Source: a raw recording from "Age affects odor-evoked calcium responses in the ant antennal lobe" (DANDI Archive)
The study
The authors image odour-evoked calcium signals in the antennal lobe of living clonal raider ants (Ooceraea biroi) and ask whether odour coding differs between young, nurse-like ants (about two weeks old) and older, forager-like ants (about two months old). Ants received five general odorants, two alarm pheromones or paraffin oil solvent; odours were at 3% or 48%.

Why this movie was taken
It is one of many recordings in that comparison, not chosen for what it shows. A 61-day-old worker is given 3% ethylpyrazine, a general odorant, triggered from 2.4 to 7.4 s. GCaMP6s (brighter when calcium rises) is in Orco-positive olfactory sensory neurons, whose axons end in the glomeruli. Two-photon, right antennal lobe; up is lateral, right is anterior, though the picture may be rotated or mirrored. Top row: mean of 4 planes 25-70 µm deep; bottom row: mean of 4 planes 85-130 µm deep, with separate contrast. Left: fluorescence. Right: dF/F against the first 3 volumes (dark grey none, brighter a rise, black a fall). 40 volumes, 1.21 s apart, 0 to 47.18 s; 0.385 µm per pixel. Only 8 of 33 planes are used, so some glomeruli are missed. Planes are aligned in x and y only; depth motion and bleaching are uncorrected and can change brightness.

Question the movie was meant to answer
Does calcium in the sensory axons change around the odour pulse in this older ant, and if so where, when and in which direction?

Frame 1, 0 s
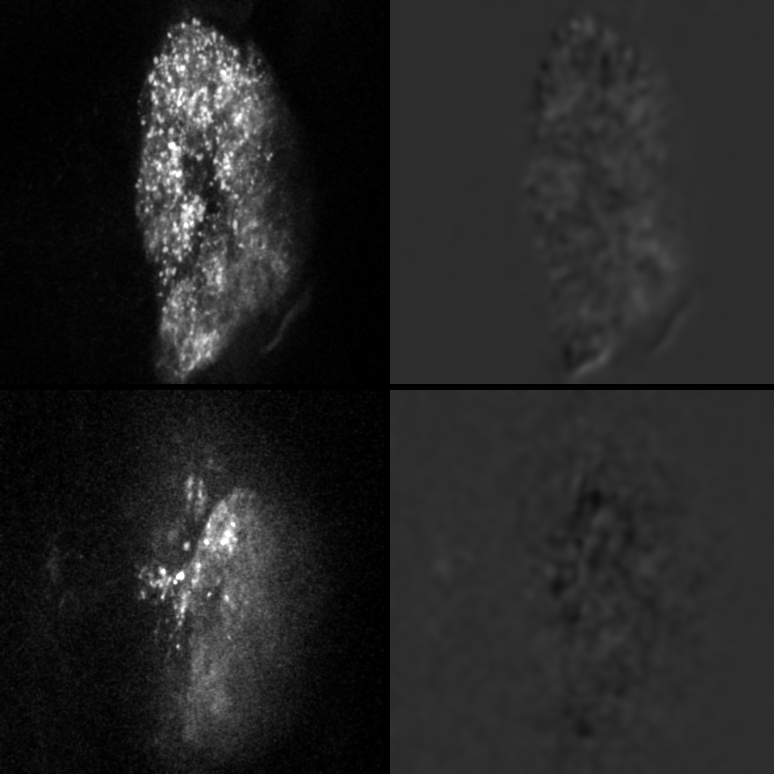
The ant's olfactory sensory axons are in their pre-odour state, with no glomerulus standing out as active. These Orco-positive neurons have their cell bodies in the antenna and send axons through the antennal nerve into the lobe. In insects generally, axons carrying the same receptor converge on one glomerulus, where they drive projection neurons and local interneurons, both unlabelled here. Odorant binding opens the receptor-Orco channel, spikes travel to the terminals, and calcium enters to trigger transmitter release. GCaMP6s reports that presynaptic calcium, so the experiment asks which axon groups ethylpyrazine recruits, before any downstream processing in the projection neurons.

In the shallower planes, the axons pack most of the lobe with bright puncta, probably terminal swellings, though accumulated indicator could look similar. They leave a darker central gap, probably neurites of unlabelled neurons. Deeper, bright puncta cluster along one margin beside a smoother, dimmer neuropil, partly blurred by scattering. This resting brightness mixes indicator level with calcium, so it does not rank activity.

The dF/F is a faint mottle around zero, expected because this volume belongs to its own baseline. The paired light and dark rims at the lobe's medial end suggest slight tissue movement rather than calcium entry.

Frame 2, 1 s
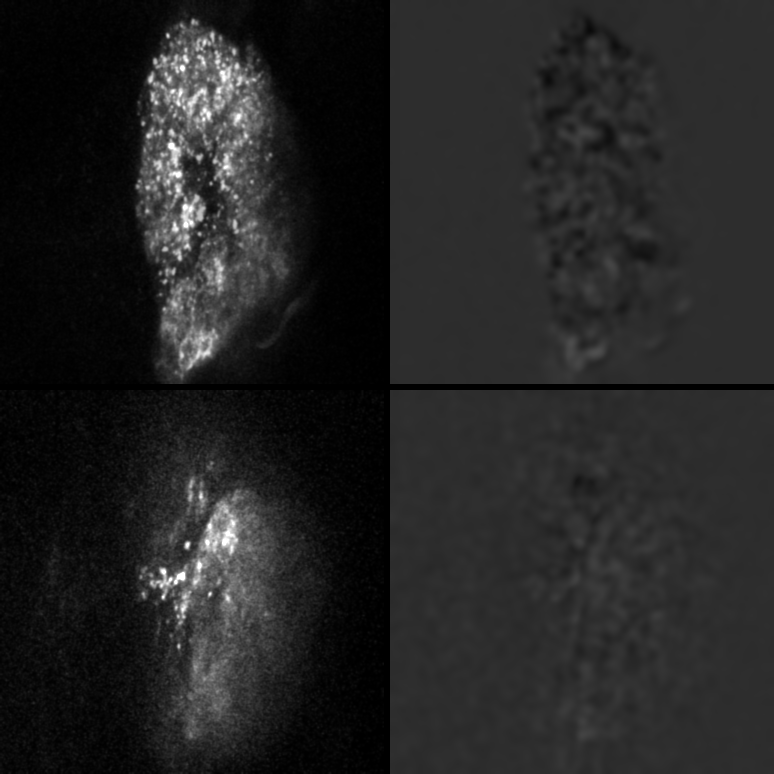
The sensory axons are still at rest, about a second before the odour trigger, and no group of terminals shows a rise in calcium shaped like a glomerulus. In the shallower planes the dF/F turns slightly darker in a fine, scattered mottle across many terminals at once, while the medial tip goes from paired dark and light rims to a faint bright patch.

Movement of the brain probably explains most of this. The thin curved strand outside the lobe has changed shape and position, and some puncta near the central gap look sharper or dimmer, as if a slightly different depth were sampled. A small shared fall in resting calcium, or bleaching, could add to the darkening, but neither predicts such a fine mix of light and dark. The deeper axons stay near zero. A real response must exceed this flicker and persist across volumes.

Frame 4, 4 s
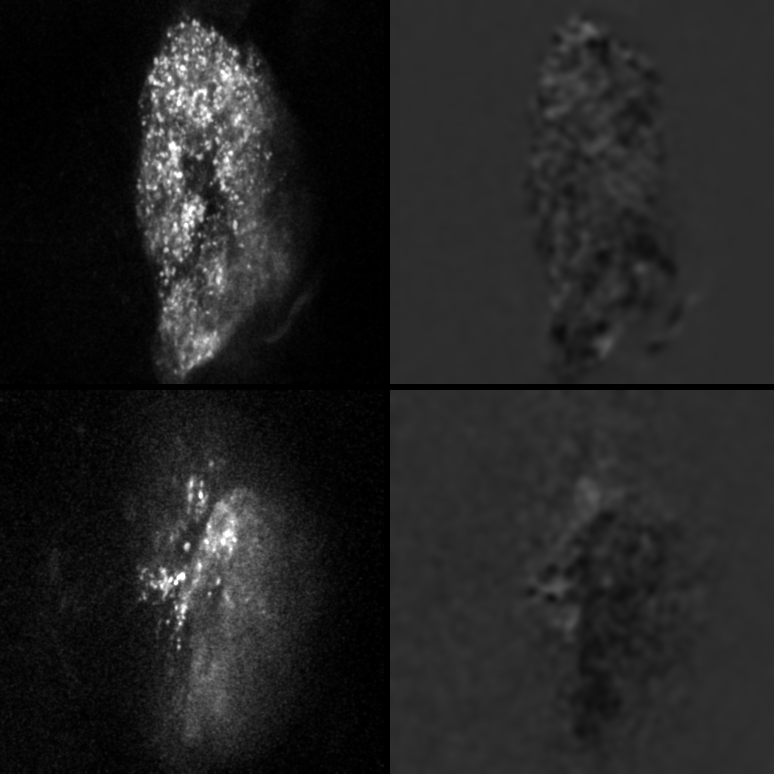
About a second after the trigger, no group of sensory terminals shows a clear glomerulus-shaped calcium rise. The main change is a broad fall in GCaMP6s signal across the smooth neuropil of the deeper planes, which had stayed near baseline until now. The fall stops sharply at the neuropil's edge, while the puncta along that margin show adjoining light and dark spots, the pattern expected if the tissue shifted.

A change in sampled depth is therefore the leading explanation, perhaps helped by an air-flow change at odour onset. A real drop is possible: in fruit flies, GABA-releasing local neurons inhibit sensory terminals, and some odorants suppress firing directly. One volume cannot separate these. The pale patch at the lateral deep puncta was already faintly present around the trigger, so it is weak evidence for excitation.

In the shallower planes, mixed mottle continues, darker medially, where the tip has reversed sign repeatedly. Odour may also not yet have reached the antenna.

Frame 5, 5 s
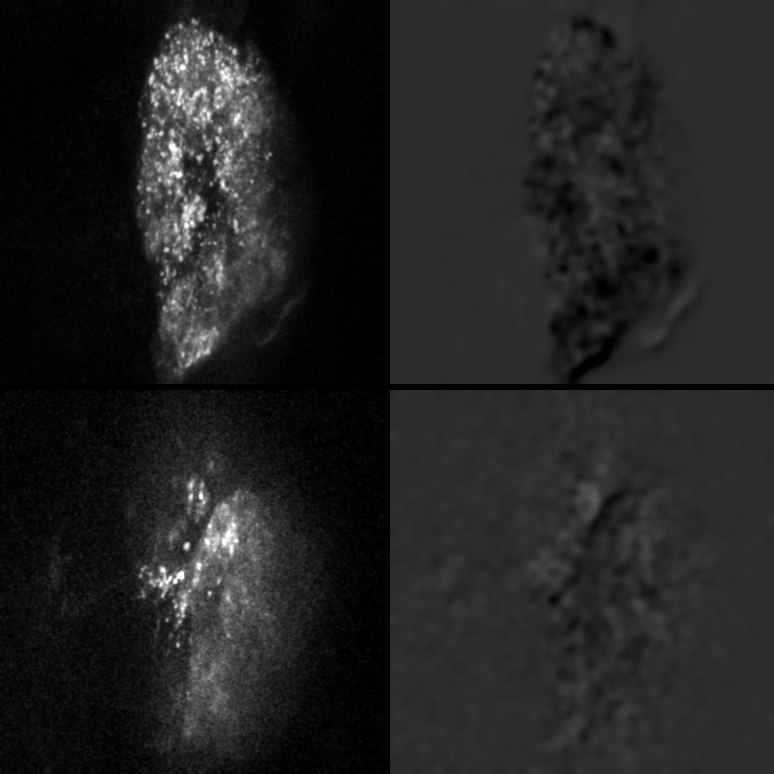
The sensory axons still show no convincing odour response, although the pulse has been on for over two seconds. In the deeper planes, the broad GCaMP6s fall has mostly reversed within one volume while the odour continues. That weakens the inhibition reading: sustained suppression of these terminals should outlast a single volume, and GCaMP6s is usually slow to report falling calcium. Tissue movement fits better, since a thin dark line now follows the neuropil's lateral edge.

In the shallower planes the signal drops further, most strongly as a narrow dark band along the anterior edge of the medial tip. The strand outside the lobe shifts at the same time, so this band probably marks the lobe's border moving inward. The scattered dark spots elsewhere could include some real calcium loss, but they form no glomerulus-shaped group.

The pale patch at the lateral deep puncta persists without clearly growing, so it remains only a candidate for weak excitation.

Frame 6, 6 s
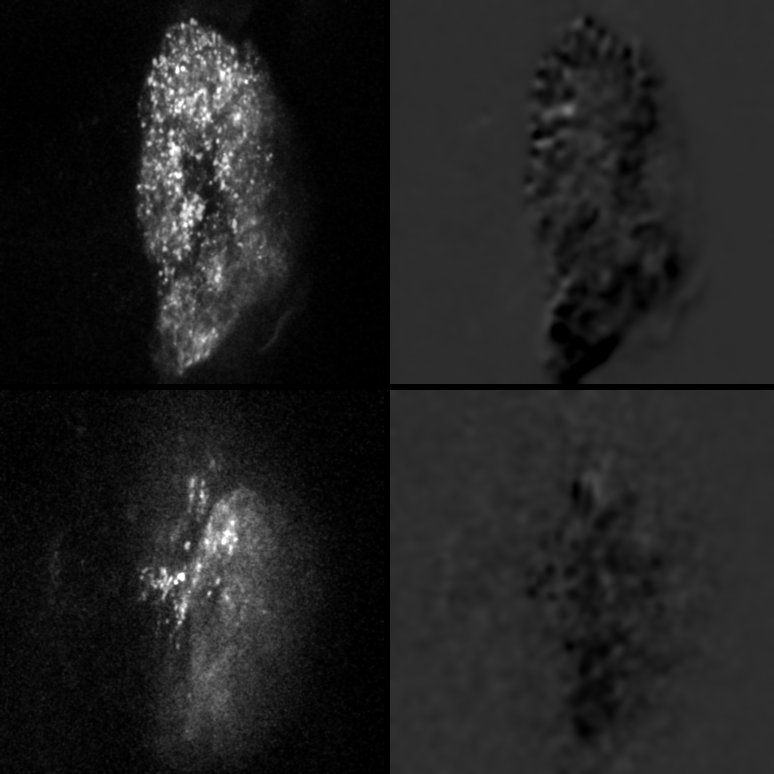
The sensory axons still give no clear excitatory response nearly four seconds into the pulse, and the one candidate has failed. The deep lateral terminals that looked weakly raised now show adjoining dark and light streaks, as displaced puncta would. Calcium entry sustained by continuing odour should have held or grown, so the earlier pale patch was probably movement too.

The broad GCaMP6s fall returns in the deeper planes, now strongest toward the neuropil's medial part. Its coming and going within single volumes again fits tissue shifting in depth better than steady inhibition.

In the shallower planes, the medial dark band has widened into much of the medial end, more than the lobe's border moving inward alone would explain. Suppressed firing there is possible, but the nearby strand has again changed shape, so a depth shift remains likelier. A few small bright spots appear among the posterior-lateral terminals, flanked by dark ones; only persistence would make them credible as activation.

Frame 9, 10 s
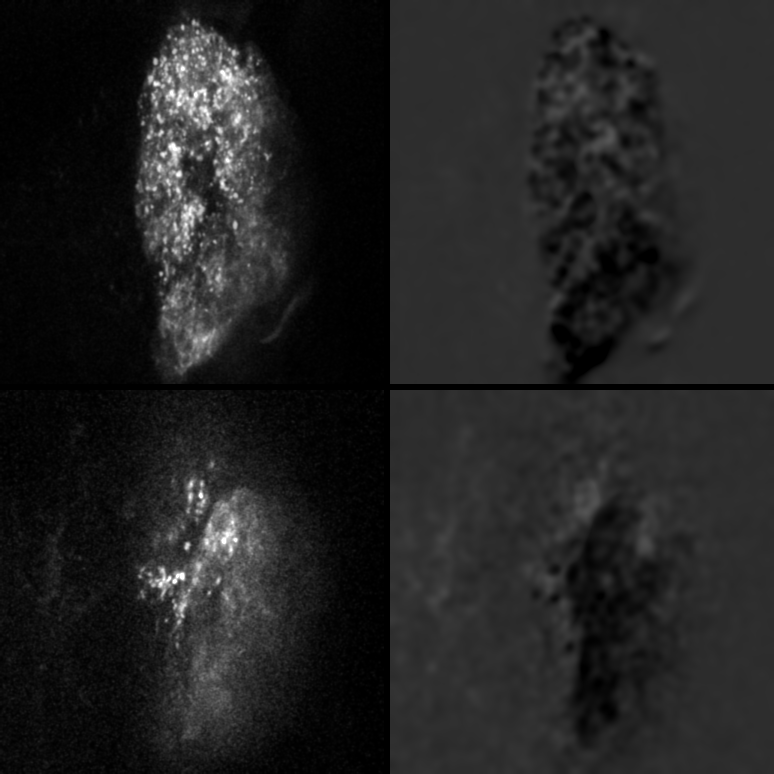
One group of sensory terminals, on the anterior side of the deep neuropil, may now be starting to gain calcium. It is indistinct from noise at 7 s, but at 8 and 10 s it stands about 10% above baseline as a small patch, while the neuropil around it stays low. That is several seconds after the trigger, but the trigger marks the valve rather than arrival at the antenna, so a delayed response is possible. Two weak volumes are not yet convincing.

The deep lateral puncta make a larger show at 8 s, brightening by about 20% as a compact oval, still raised at 10 s. They are probably not responding. The same site was already raised at the trigger and lost its rise by 6 s while odour should have been on, and its individual puncta become sharper and more numerous as it brightens. Terminals moving into the sampled depth would do this, and the strand outside the lobe shifts as well.

The fall across the deep neuropil no longer comes and goes but stays low with a sharp border. Prolonged inhibition is possible, but a depth shift, perhaps with bleaching, is likelier. The shallow medial terminals also stay low, and the posterior-lateral bright spots of 6 s have not persisted, so they probably were not activation.

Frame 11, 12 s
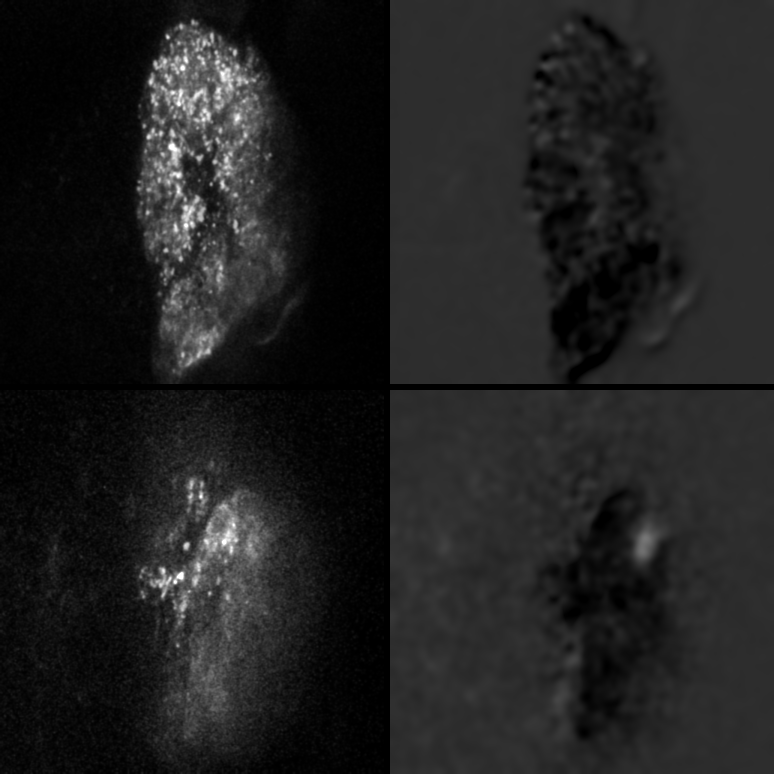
Sensory axons in one compact group on the anterior side of the deep neuropil are now clearly gaining calcium, the first convincing activation. The patch jumps from about 10% above baseline at 10 s to 25% at 11 s and nearly 30% at 12 s, and its terminals also brighten in the fluorescence itself. It measures roughly 13 by 7 µm, as expected if axons sharing one receptor fill one glomerulus. The surrounding neuropil dims over the same volumes, so the rise is not a general change in brightness.

The timing is late, nearly five seconds after the trigger should have ended, but it recurs. In another trial of this odour in the same ant, terminals at the matching place begin rising at 8 to 10 s; when this ant receives isopropanol they do not rise at all. Movement alone would not be expected to follow the odour in this way, so an ethylpyrazine response is the likeliest reading. The odour probably reaches the antenna well after the trigger, although firing at odour offset could also contribute.

The deep lateral oval has faded to baseline, as a group moving out of the sampled depth would. The shallow terminals hold their level at 11 s and darken further at 12 s. These broad falls do not by themselves show inhibition.

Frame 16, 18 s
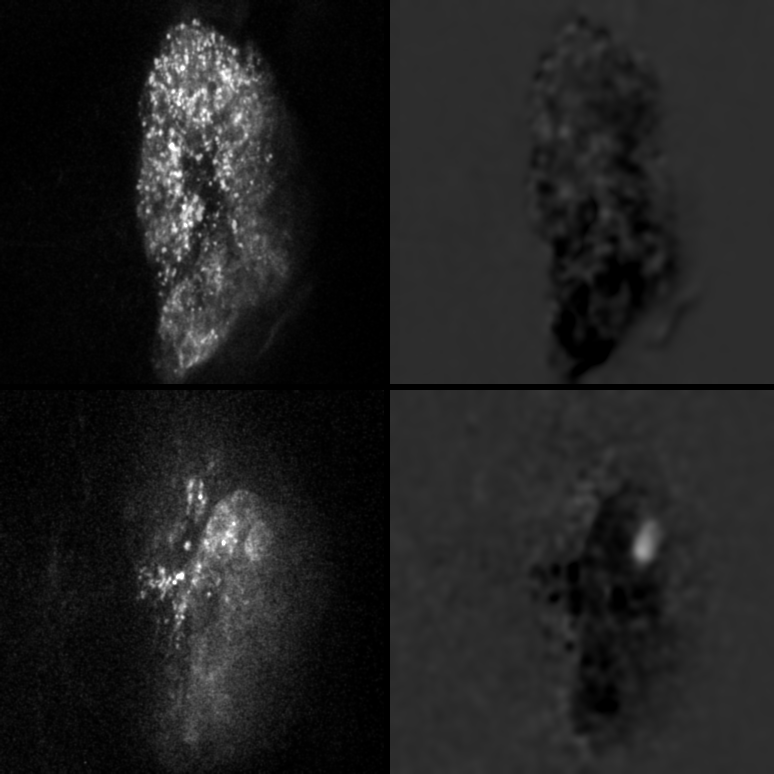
One glomerulus-like group of sensory terminals on the anterior side of the deep neuropil now holds a sustained rise in GCaMP6s signal, so calcium there is still elevated about 11 s after the trigger should have ended. The patch climbs from nearly 30% to just over 40% above baseline, more slowly than from 10 to 12 s, and stays fixed as a filled oval. In the fluorescence, the same terminals now stand out as a rounded unit beside their neighbour, as expected if axons sharing a receptor fill one glomerulus.

The rise holds while the strand outside the lobe and the shallow mottle keep fluctuating, which argues against jitter. Slow depth drift could alter its brightness, but it is a poor sole cause, because the same unit rises in another ethylpyrazine trial in this ant and not with isopropanol.

Slow GCaMP6s decay alone cannot explain a signal still growing this late; continued firing, perhaps because odour lingers around the antenna, is probably needed. In flies, strong odour pulses can leave sensory neurons firing after the pulse, though that was shown over seconds (PMC4994068). The shallow lateral terminals move somewhat toward baseline, but the medial ones and deep neuropil stay low, with inhibition still unproven.

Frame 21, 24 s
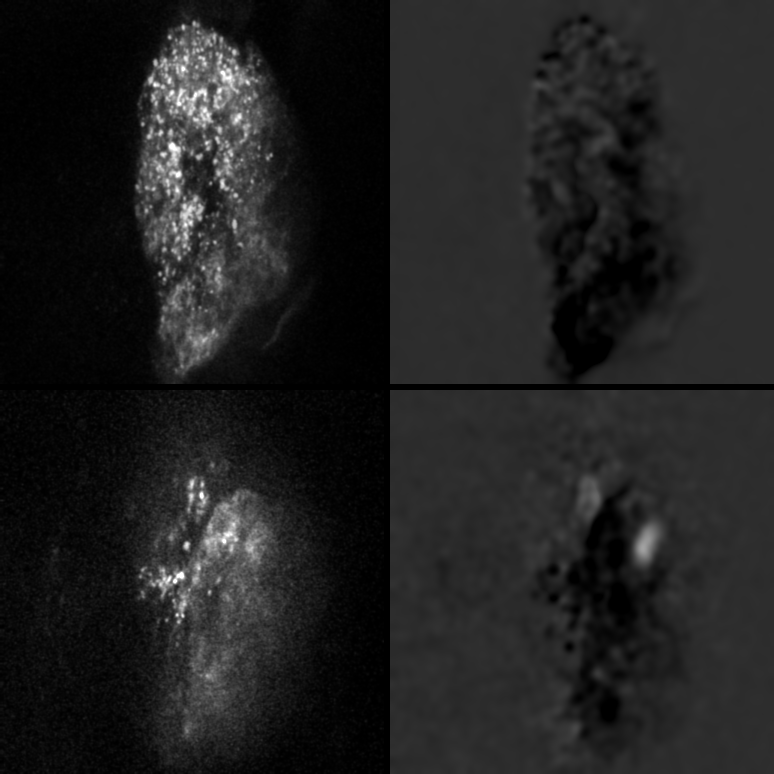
The anterior group of deep sensory terminals has almost stopped gaining signal and holds a plateau, so calcium entry and clearance there may now roughly balance. The oval keeps its place at about 40 to 50% above baseline from 18 to 24 s. It flickers by several percent, in part together with the surrounding neuropil: both brighten slightly at 19 s and dim at the next volume. Movement therefore probably modulates the signal, but the flicker is small beside the rise. Elevation almost 17 s after the scheduled end of the pulse implies continued firing, lingering odour or unusually slow clearance.

Another small group, near the medial end of the deep neuropil, now falls more than its surroundings, to nearly 30% below its starting fluorescence against about 16% around it. Inhibition of one receptor class would look like this, and in flies some odours suppress sensory firing and the calcium in the terminals (PMC5676773). A matching spot darkens in the other ethylpyrazine trial but not similarly with isopropanol, so the idea is credible, though drift could still contribute.

The deep lateral oval returns faintly at 22 s, weakens at 23 s and is clearer at 24 s. The strand outside the lobe and the shallow mottle change in the same volume, so this unit is probably moving in and out of the sampled depth.

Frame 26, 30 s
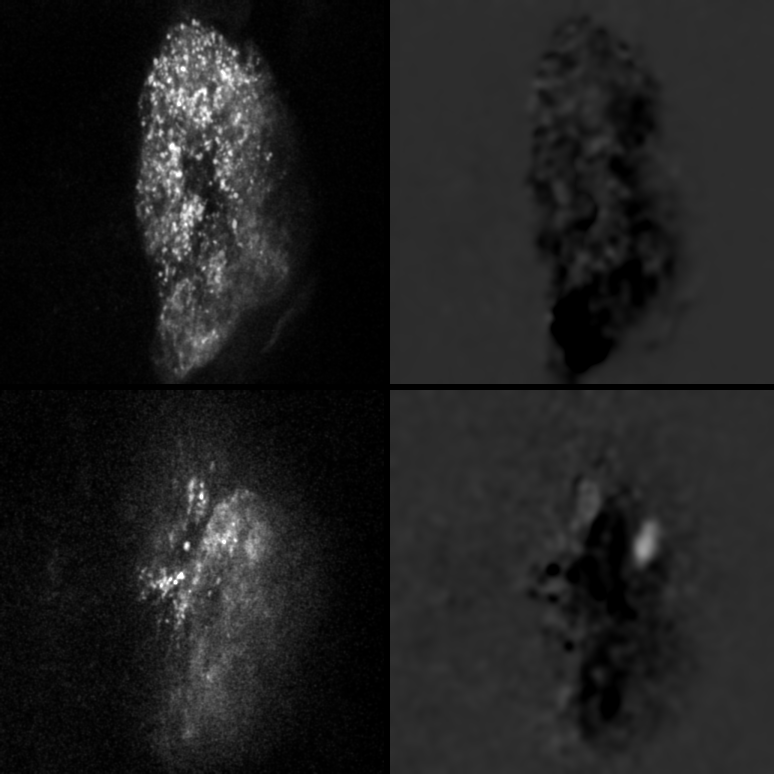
The anterior group of deep sensory terminals keeps its raised GCaMP6s signal, now almost 23 s after the pulse should have ended. The oval stays in place, and its slight dimming at 29 and 30 s, to a little over 40% above baseline, is no larger than earlier flicker, so recovery has not clearly begun. GCaMP6s normally decays within a few seconds once firing stops, so these axons are probably still firing, or clearing calcium very slowly. Long elevation is not peculiar to this trial: the same group also stays raised in the other ethylpyrazine trial in this ant, and a strong 3-hexanone pulse in a young ant keeps deep terminals bright for tens of seconds.

The deep lateral oval stays raised from 25 to 28 s, strongest at 28 s, then weakens at 29 s, with a thin dark rim beside it, which supports movement over firing.

In the shallower planes, the medial terminals merge into a compact, nearly uniform dark region about 20% below baseline, while the lateral ones stay only about 6 to 8% below. Uniform bleaching would not separate them this way. Tilt or depth drift could explain the split, but the medial terminals also fall more than the lateral ones in the other ethylpyrazine trial, and less strikingly with isopropanol, so local suppression remains possible.

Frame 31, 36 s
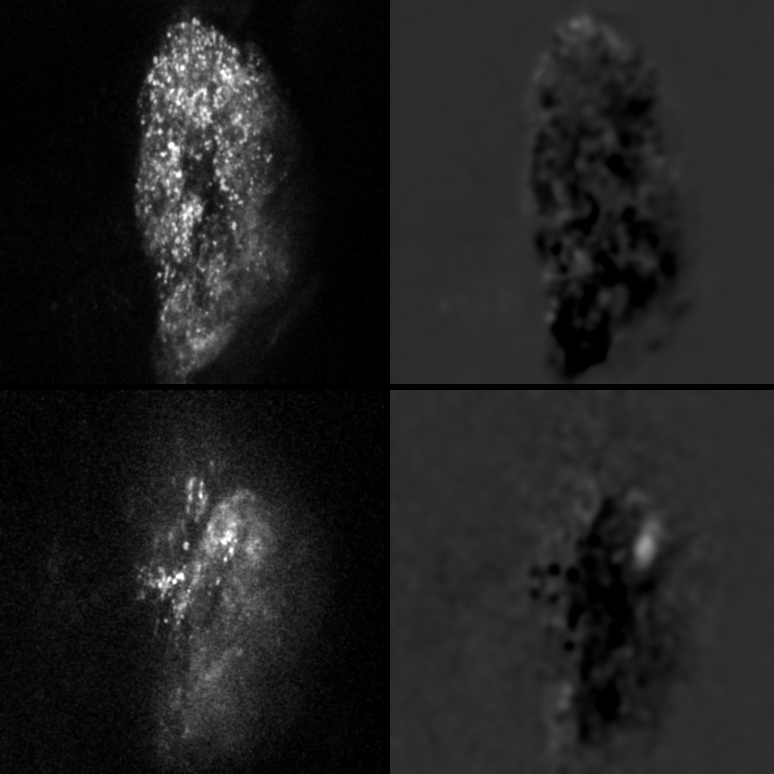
The anterior group of deep sensory terminals still holds its raised GCaMP6s signal, nearly 29 s after the pulse should have ended, with no clear recovery. The oval dips below 40% above baseline at 33 s, is back near 50% at 35 s and falls to about 40% at 36 s, when it also narrows. Nearby puncta sharpen and the strand outside the lobe blurs in that last volume, so a depth shift explains the fluctuation better than falling calcium. Such a long plateau outlasts the nominal pulse greatly, but it is how this group behaves in the other ethylpyrazine trial too, so persistent firing or lingering odour is likelier than drift alone.

The deep lateral oval is lost by 31 s and does not return as a filled unit, consistent with movement.

In the shallower planes, the compact medial dark region I described at 30 s becomes patchy, partly re-forms at 35 s and is patchy again at 36 s, while the lateral tip rises slightly above baseline. Averaged over the medial terminals, however, the signal stays close to 20% below baseline throughout. The changing texture therefore reflects movement, while the average fall persists; slow drift, bleaching and lasting suppression all remain possible causes.

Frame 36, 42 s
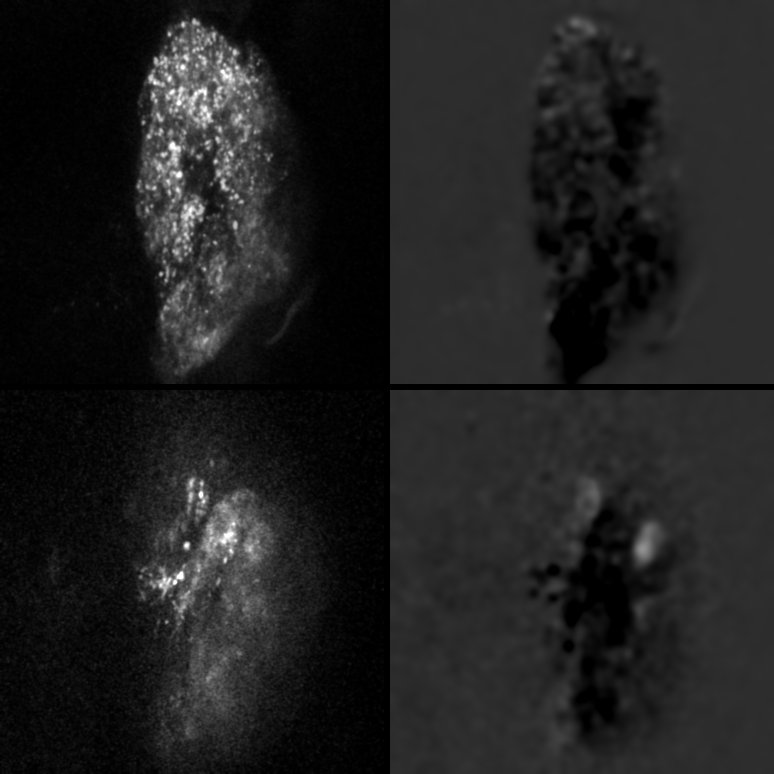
The anterior group of deep sensory terminals is losing part of its calcium signal, about 35 s after the pulse should have ended. The oval now sits at roughly 30 to 37% above baseline, below the 40 to 50% typical of the plateau. The drop is the lowest at 38 s and is only partly regained by 42 s, while the surrounding neuropil hardly changes. A slow decline of activity, or of odour at the antenna, would do this. The oval is wide at 38 s, narrow at 40 s and wider again by 41 s, so movement still adds flicker and the start of recovery cannot be timed exactly.

The deep lateral oval, which I thought was gone, returns at 38 s, breaks into a curved rim at 39 s, is weak at 40 and 41 s, and reappears at 42 s. That rim is easier to explain by tissue displacement than by repeated firing.

The shallow medial terminals form a compact dark region again from 39 to 42 s, still about 20% below baseline, so the break-up at 36 s was a change of texture. Lasting suppression is therefore not excluded, but with no reversal tied to the odour, slow tilt, depth drift and bleaching remain strong alternatives.

